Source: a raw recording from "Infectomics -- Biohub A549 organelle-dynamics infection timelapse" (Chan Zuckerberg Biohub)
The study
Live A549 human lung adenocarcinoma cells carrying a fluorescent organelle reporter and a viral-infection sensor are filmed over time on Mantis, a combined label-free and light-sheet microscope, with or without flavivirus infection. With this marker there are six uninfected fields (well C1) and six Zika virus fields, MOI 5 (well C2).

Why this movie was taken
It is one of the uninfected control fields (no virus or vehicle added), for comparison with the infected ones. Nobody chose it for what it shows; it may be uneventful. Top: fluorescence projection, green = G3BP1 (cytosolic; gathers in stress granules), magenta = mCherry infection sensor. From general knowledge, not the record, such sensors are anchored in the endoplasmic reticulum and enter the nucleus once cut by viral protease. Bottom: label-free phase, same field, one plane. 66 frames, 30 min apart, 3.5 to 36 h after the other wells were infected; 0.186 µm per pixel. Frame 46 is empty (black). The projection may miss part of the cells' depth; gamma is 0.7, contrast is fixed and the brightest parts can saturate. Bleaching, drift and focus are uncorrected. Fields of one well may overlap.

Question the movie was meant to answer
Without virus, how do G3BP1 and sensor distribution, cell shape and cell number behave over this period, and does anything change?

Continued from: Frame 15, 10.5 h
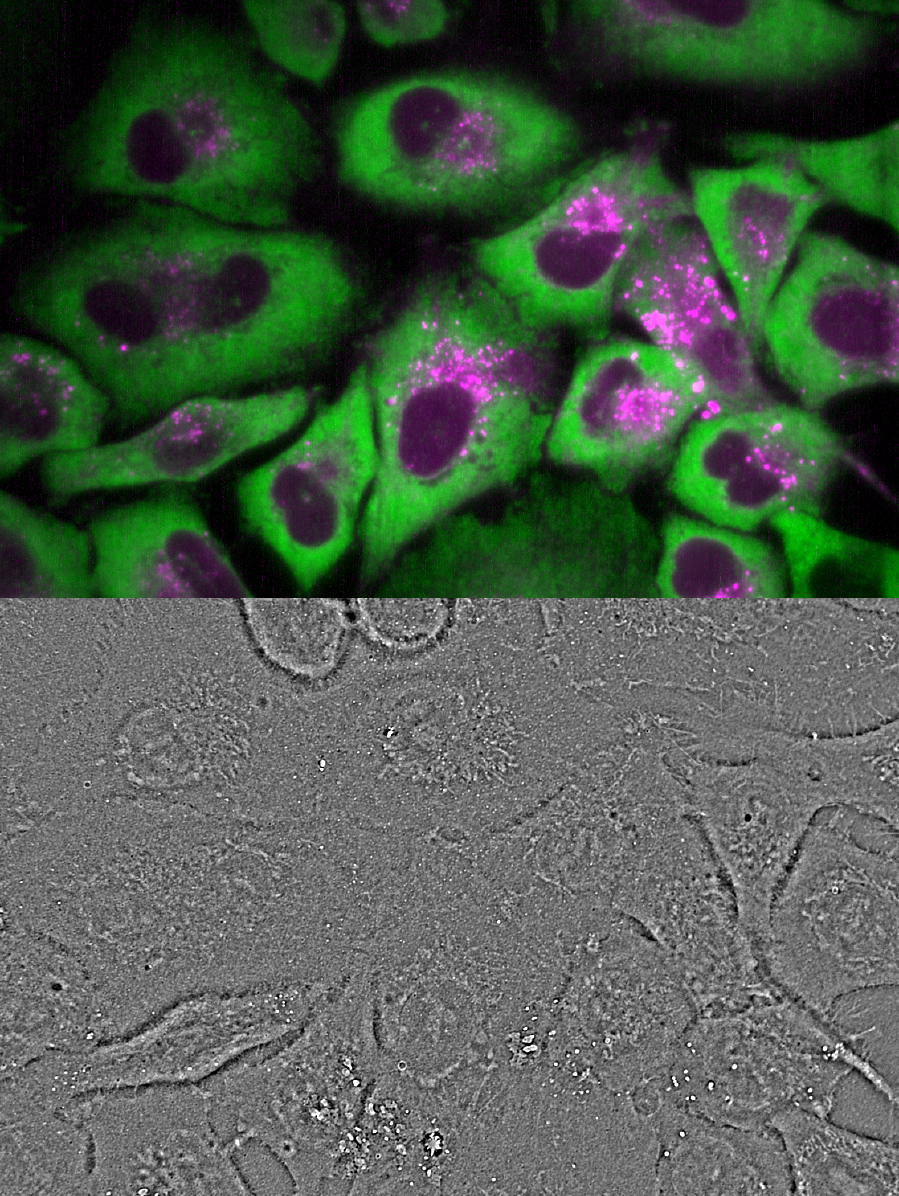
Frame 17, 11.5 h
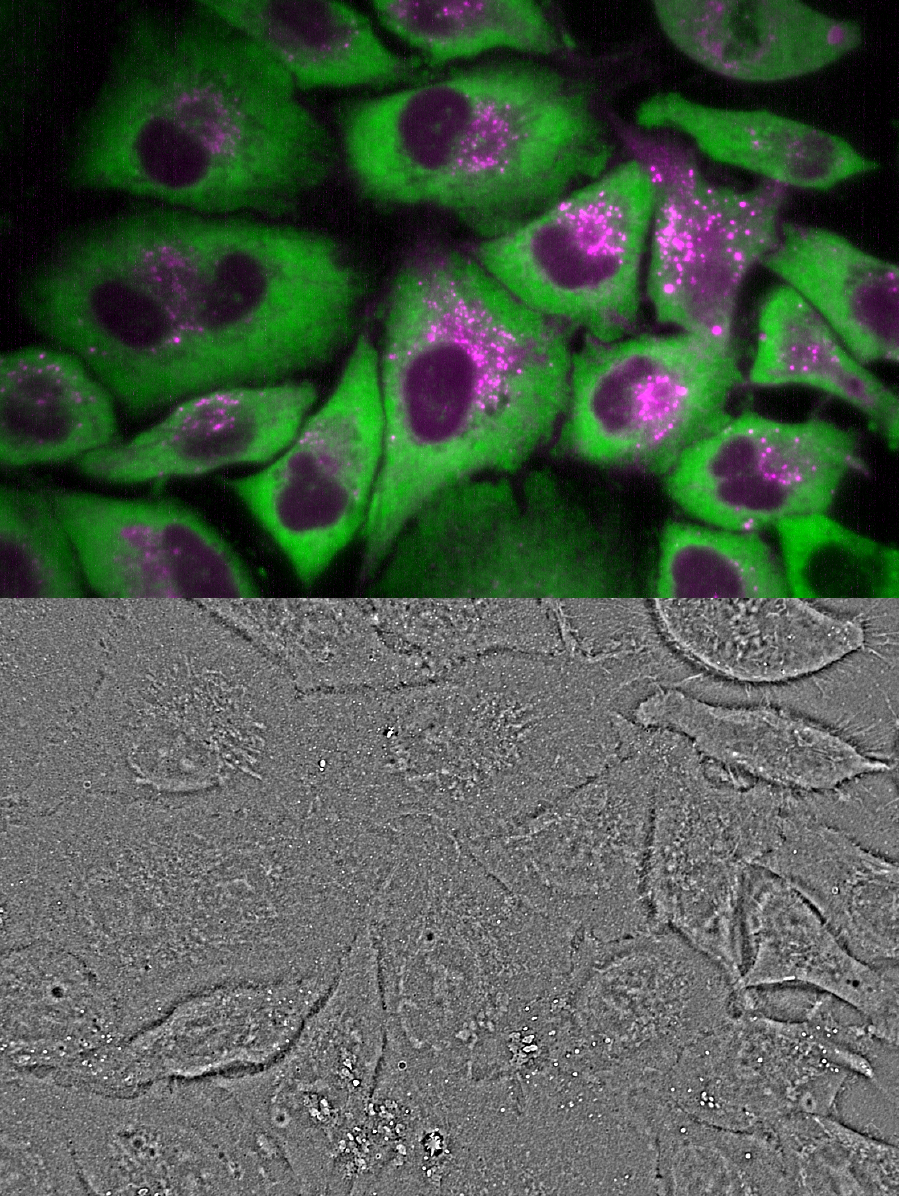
A fifth cell, a broad one at the top-right edge, has probably entered mitosis. At 11.0 h it was still widely spread with a dark nucleus, but by 11.5 h it is a thick, smooth-edged body ringed by retraction fibres. G3BP1 now fills most of its former nuclear region, leaving a small dark patch that is probably condensed chromosomes, so the envelope has likely broken down. The fourth division is confirmed: the top-edge pair flattened by 11.0 h and now shows G3BP1-excluding nuclei with puncta beside them.

The upper-right cell, which had been migrating out of the field, has turned back: by 11.5 h it lies fully in view as a narrow spindle beneath the rounded cell, so its rightward polarity did not last. The low-G3BP1 cell has freed its rear and spread into a broad triangle, its nucleus moving upward and its puncta dispersing. The slender cell compacted at 11.0 h, then moved down into the space this opened, trading places with it; contact with its neighbours may have redirected it.

The earlier upper daughter's nucleus remains lobed. G3BP1 forms no granules, and nuclear mCherry shows no clear rise.

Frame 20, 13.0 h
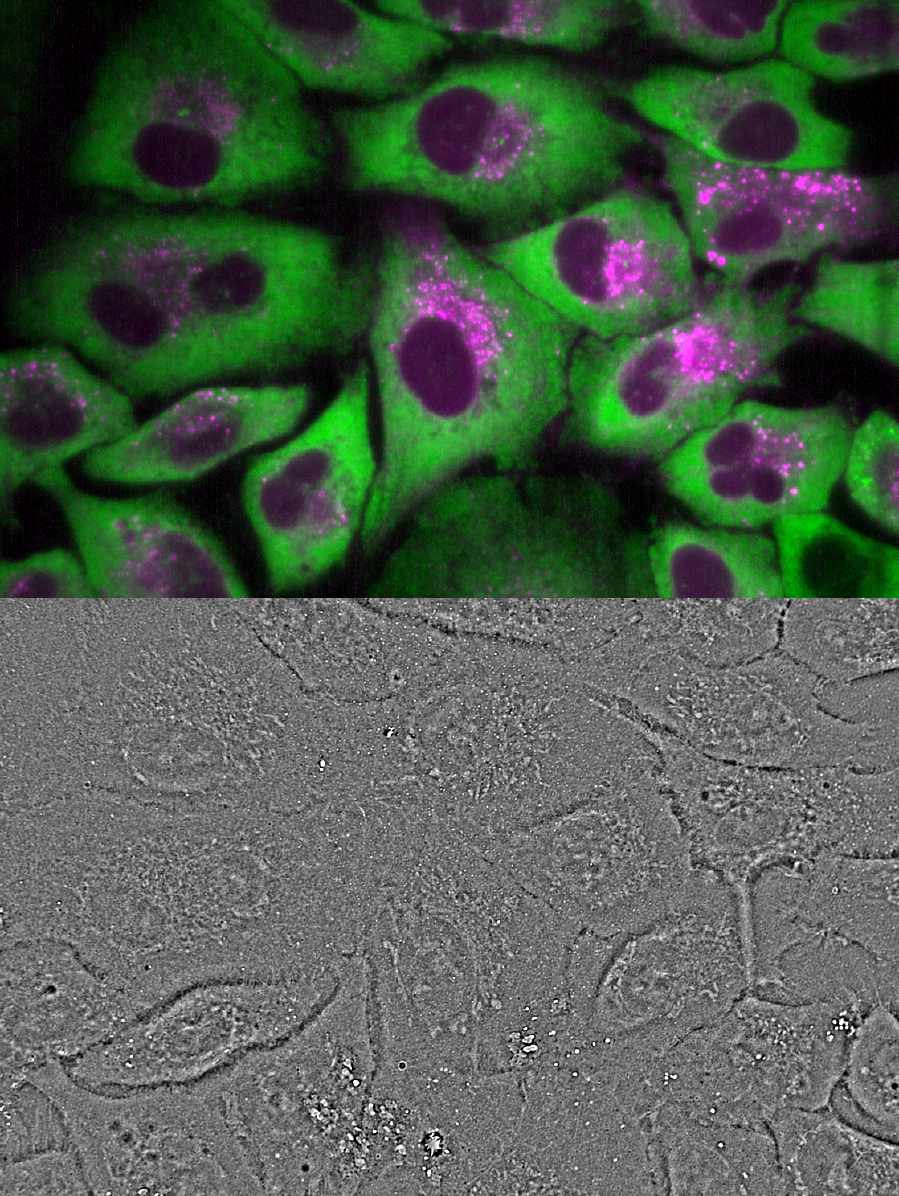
The fifth mitosis is now confirmed. By 12.0 h the rounded cell at the top-right edge had become two daughters with G3BP1-excluding nuclei, and by 13.0 h they have flattened against each other along a shared border. Below them, the returning upper-right cell has broadened again and shows a clear nucleus.

Further down, cells rearrange around an opening gap. As the slender cell withdrew toward the right edge, the low-G3BP1 cell spread rightward, its nucleus moved up and its lower body thinned to a tether still attached below, probably a retracting tail under tension. The cell below pushes a ragged lamella toward the gap, with puncta gathered on that side of its nucleus, perhaps because its centrosome and microtubules are polarising forward.

The earlier upper daughter's nucleus has resolved into three rounded bodies, joined or separate, strengthening the case for missegregation.

A cell cut off by the right edge, probably the slender one, shows several small bright G3BP1 foci at 13.0 h that do not coincide with its sensor puncta. The part in view was nearly smooth at 12.5 h, so these are probably newly formed stress granules, though it is too close to the edge to see whole. Elsewhere G3BP1 stays smooth, and nuclear mCherry shows no clear rise.

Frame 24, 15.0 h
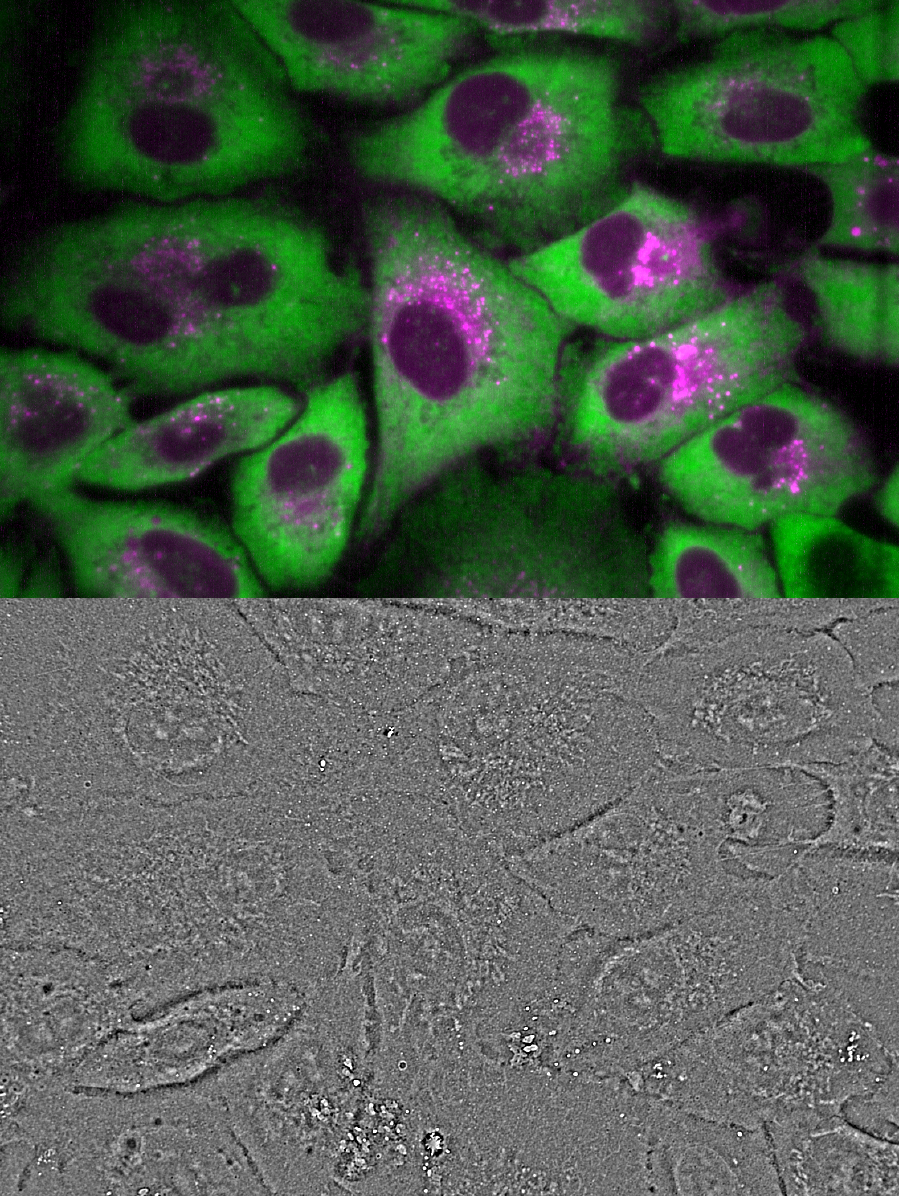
Cells are trading territory by migration, and no new mitosis appears. The low-G3BP1 cell released its lower tether by 13.5 h and moved right, its nucleus reaching the field edge by 15.0 h. Fine fibres behind it at 14.0–14.5 h are probably adhesions yielding late as its rear retracted.

Its neighbours respond unevenly. The cell below advanced its lamella into the vacated space, and its puncta stay on the leading side of the nucleus, supporting the proposed forward polarisation. The punctate cell above held back until 15.0 h, when it projected into the gap. The thin process carries faint mCherry but little G3BP1 and meets a small rounded body in phase, perhaps a ruffle or bleb, though debris is possible.

The multilobed nucleus now looks largely continuous, so its three bodies were probably joined lobes; this weakens, without excluding, missegregation. Its puncta have clustered beside it.

The edge cell's G3BP1 foci persisted at 13.5 h and were gone by 14.0 h, when a similar area of the cell was still in view with smooth G3BP1. They were therefore transient condensates lasting roughly an hour or less, as reversible stress granules would be. Nothing here reports the trigger; a brief translation block is possible, and raised G3BP1 can by itself drive granules (PMC13036192). Elsewhere G3BP1 stays smooth, with no clear nuclear mCherry rise.

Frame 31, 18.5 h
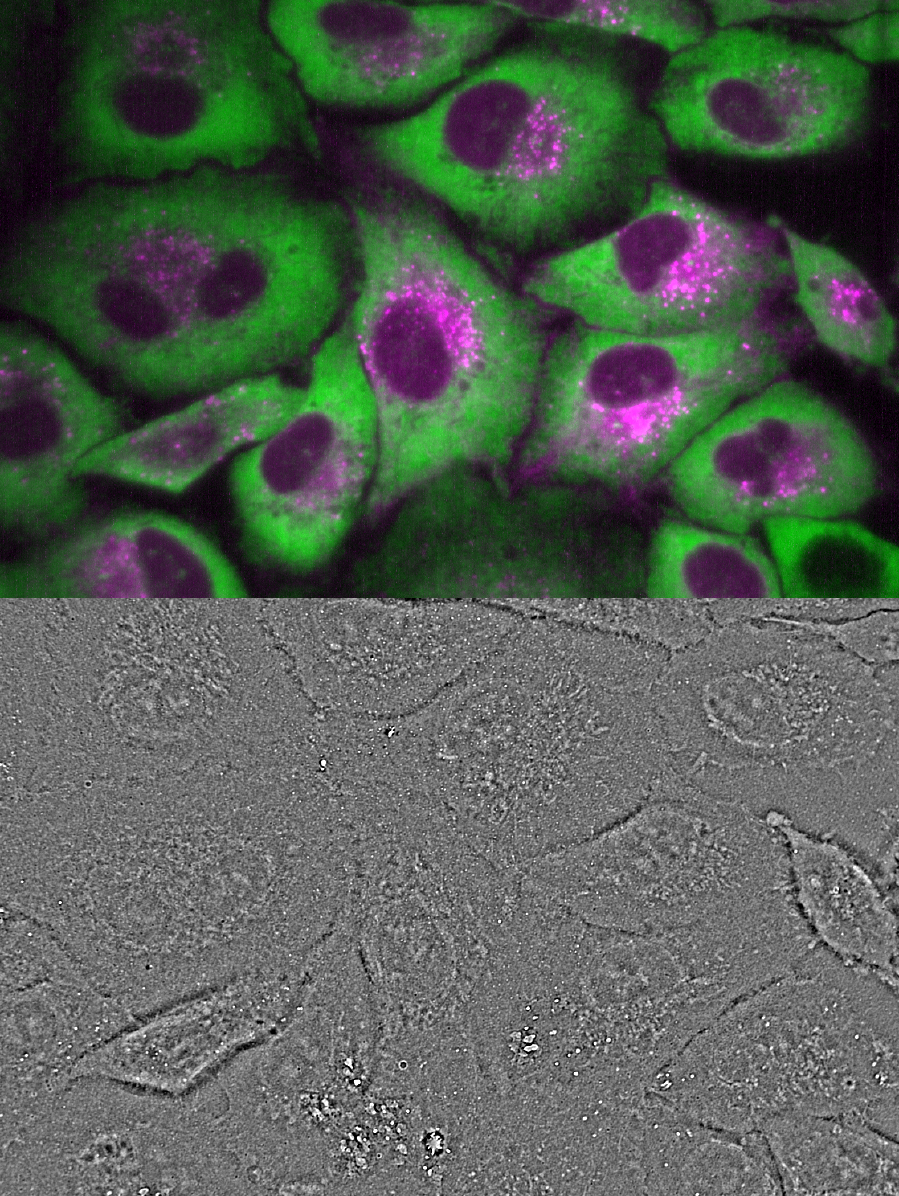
The cells keep migrating and reorganising inside, and I see no new mitosis within the field since the fifth ended near 12 h, although with so few cells a lull could be chance. The punctate cell beside the gap advanced slowly, its nucleus moving about 6 µm and its puncta fanning out, whereas its thin process and rounded body had gone by 15.5 h, fitting a transient ruffle or bleb. The low-G3BP1 cell left the field. The bright cell at that edge was broad at 17.5 h but is a thick, compact spindle with central puncta and a small, indistinct nucleus by 18.5 h. It may have pulled in its spread margin, or be a daughter of a division just outside the field near 18 h.

The cell below swung its puncta from the gap side to beneath its nucleus between 16.5 and 17.5 h, as a G3BP1-poor lamella with faint mCherry spread down and left. Its polarity may have turned with its centrosome, so the forward bias I proposed was not lasting.

The lobed nucleus persists, with puncta in its cleft. The slender lower-left cell's nuclear outline blurred, perhaps because the cell is thick or partly outside the projection. G3BP1 stays smooth, and nuclear mCherry shows no clear rise.

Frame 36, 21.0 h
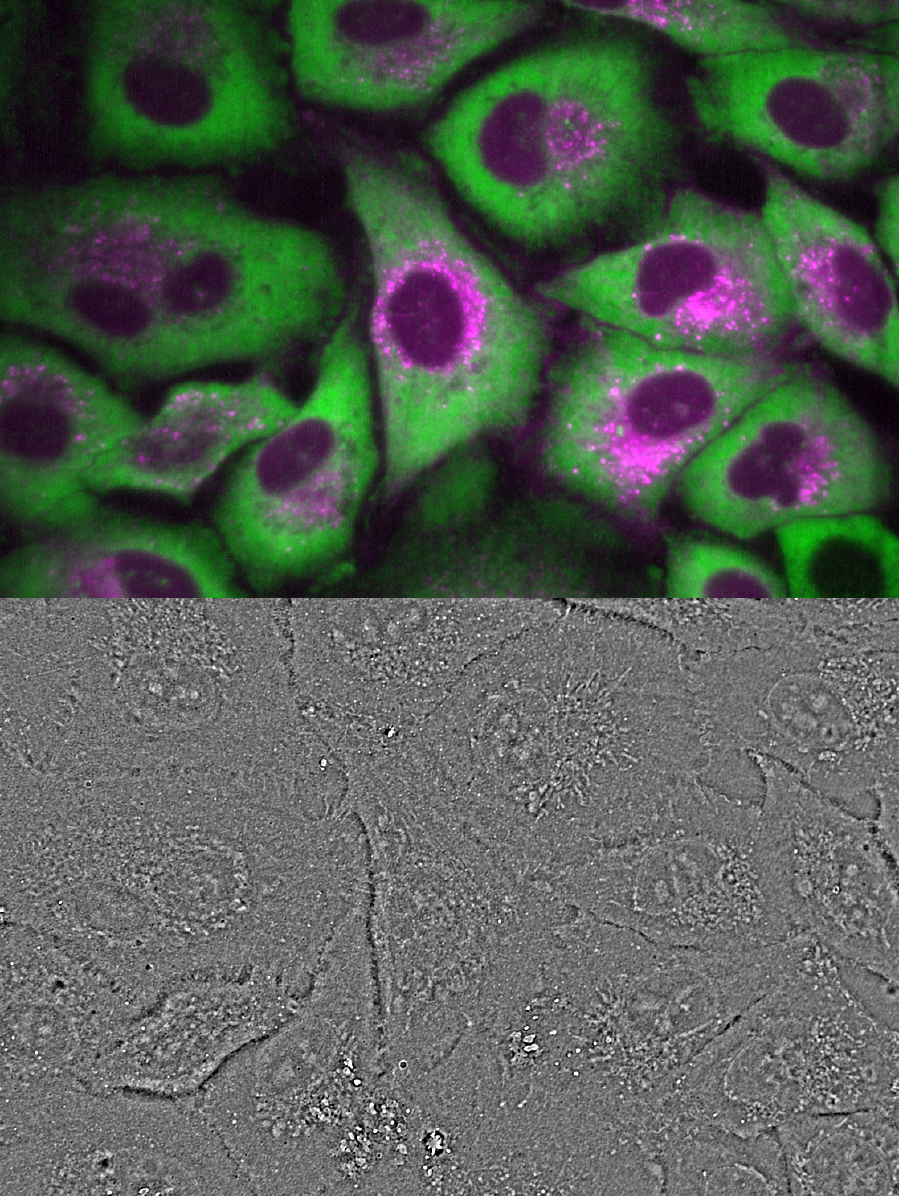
The gap at the right is closing by cell spreading, with no new mitosis seen inside the field. The compact spindle cell enlarged and moved inward from 19.0 h; by 21.0 h it shows a clear G3BP1-excluding nucleus, larger than at 19.0 h, with puncta beside it and a long border with the punctate cell. A second bright cell came into view against its far side at 19.0 h. Re-spreading beside a partner while the nucleus enlarges is what daughters do in early G1, so an off-field division near 18 h is at least as likely as a temporary contraction. As the new contact formed, the punctate cell put out a ragged lamella upward into the remaining gap, perhaps redirected by its neighbour.

The cell below moved its nucleus about 7 µm, and its lower-left lamella gained G3BP1 and puncta, so cytosol and organelles probably followed the protrusion. The large central cell's puncta spread from one side to encircle its nucleus; an earlier cell did this before mitosis, but that alone is not enough to predict division.

The slender lower-left cell shortened and broadened, which supports thickness as the cause of its blurred nuclear outline. The lobed nucleus persists, G3BP1 stays granule-free, and nuclear mCherry shows no clear rise.

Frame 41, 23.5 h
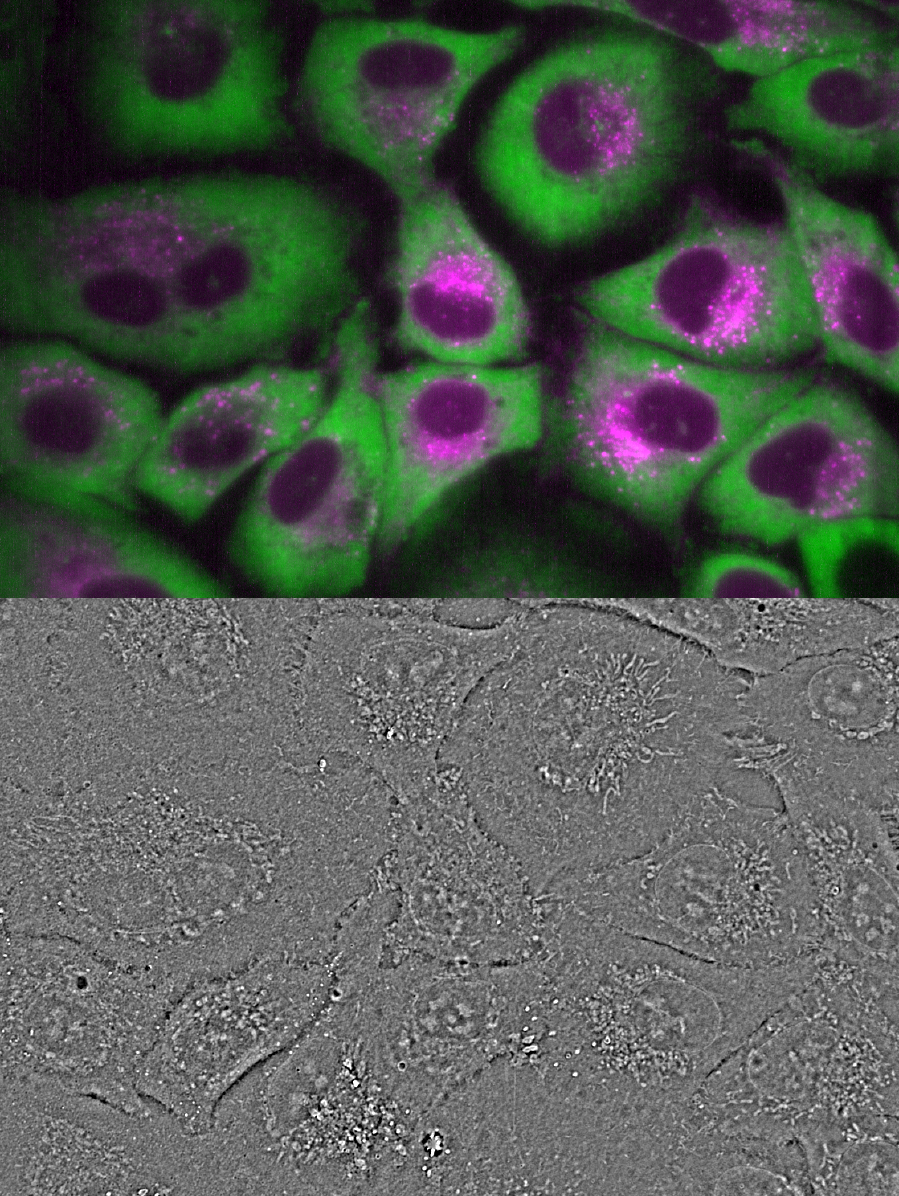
The large central cell has gone through the sixth mitosis, ending the lull. At 21.5 h it was spread with an intact nucleus; by 22.0 h it had rounded to roughly 20 by 27 µm, with a dark transverse chromosome zone and sensor puncta in two groups on opposite sides, so it was in metaphase or early anaphase. This is the second dividing cell with puncta encircling its nucleus beforehand, which strengthens the link without making it predictive. By 22.5 h its daughters lay apart along the axis of those groups, so organelles were partitioned to both. By 23.5 h their G3BP1-excluding nuclei had enlarged and they had flattened, with puncta on the side away from their shared border. The upper daughter's notched nucleus at 23.0 h soon smoothed, unlike the persistent lobing seen earlier.

The cell above now tapers down to meet this daughter, entering vacated space. The older lobed nucleus has become a fuller shape with one shallow notch, further weakening missegregation. The slender lower-left cell, broader, shows its nucleus clearly again. G3BP1 stays granule-free, and interphase nuclei show no clear mCherry rise.

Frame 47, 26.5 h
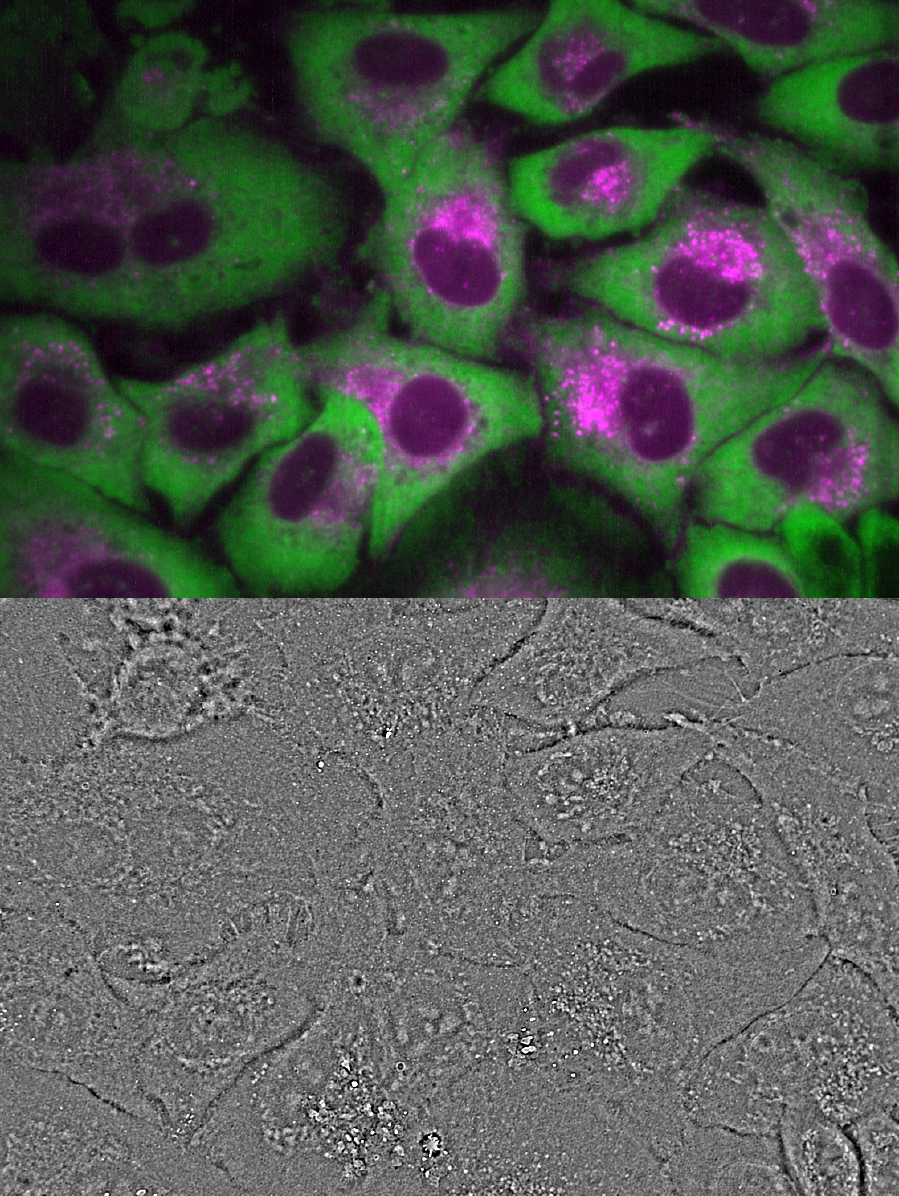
The large, G3BP1-bright upper cell has completed the seventh mitosis. At 25.5 h G3BP1 had filled its nuclear region while the body was still broad, so its envelope had probably broken down just before rounding. By 26.5 h two smaller daughters with re-formed, G3BP1-excluding nuclei and juxtanuclear puncta flank a new gap. Its puncta had not clearly encircled the nucleus beforehand, which weakens that link to division. At the lower-right corner, the G3BP1-bright cell that carries no visible sensor has divided too, the eighth seen: it was spread at 24.5 h, rounded with G3BP1 around a small dark zone at 25.0–25.5 h, and is now two abutting cells, the clearer with a G3BP1-excluding nucleus.

The upper-left cell was spread at 25.5 h but is now a compact body about 15 µm across with ragged, G3BP1-containing margins. Mitosis, with part of it outside the projected depth, or death are both possible.

The lower daughter of the sixth division has moved its puncta from beneath its nucleus to the side. The upper daughter's nucleus is notched again beside its puncta, so its smoothing was brief. G3BP1 stays granule-free, with no clear nuclear mCherry rise.

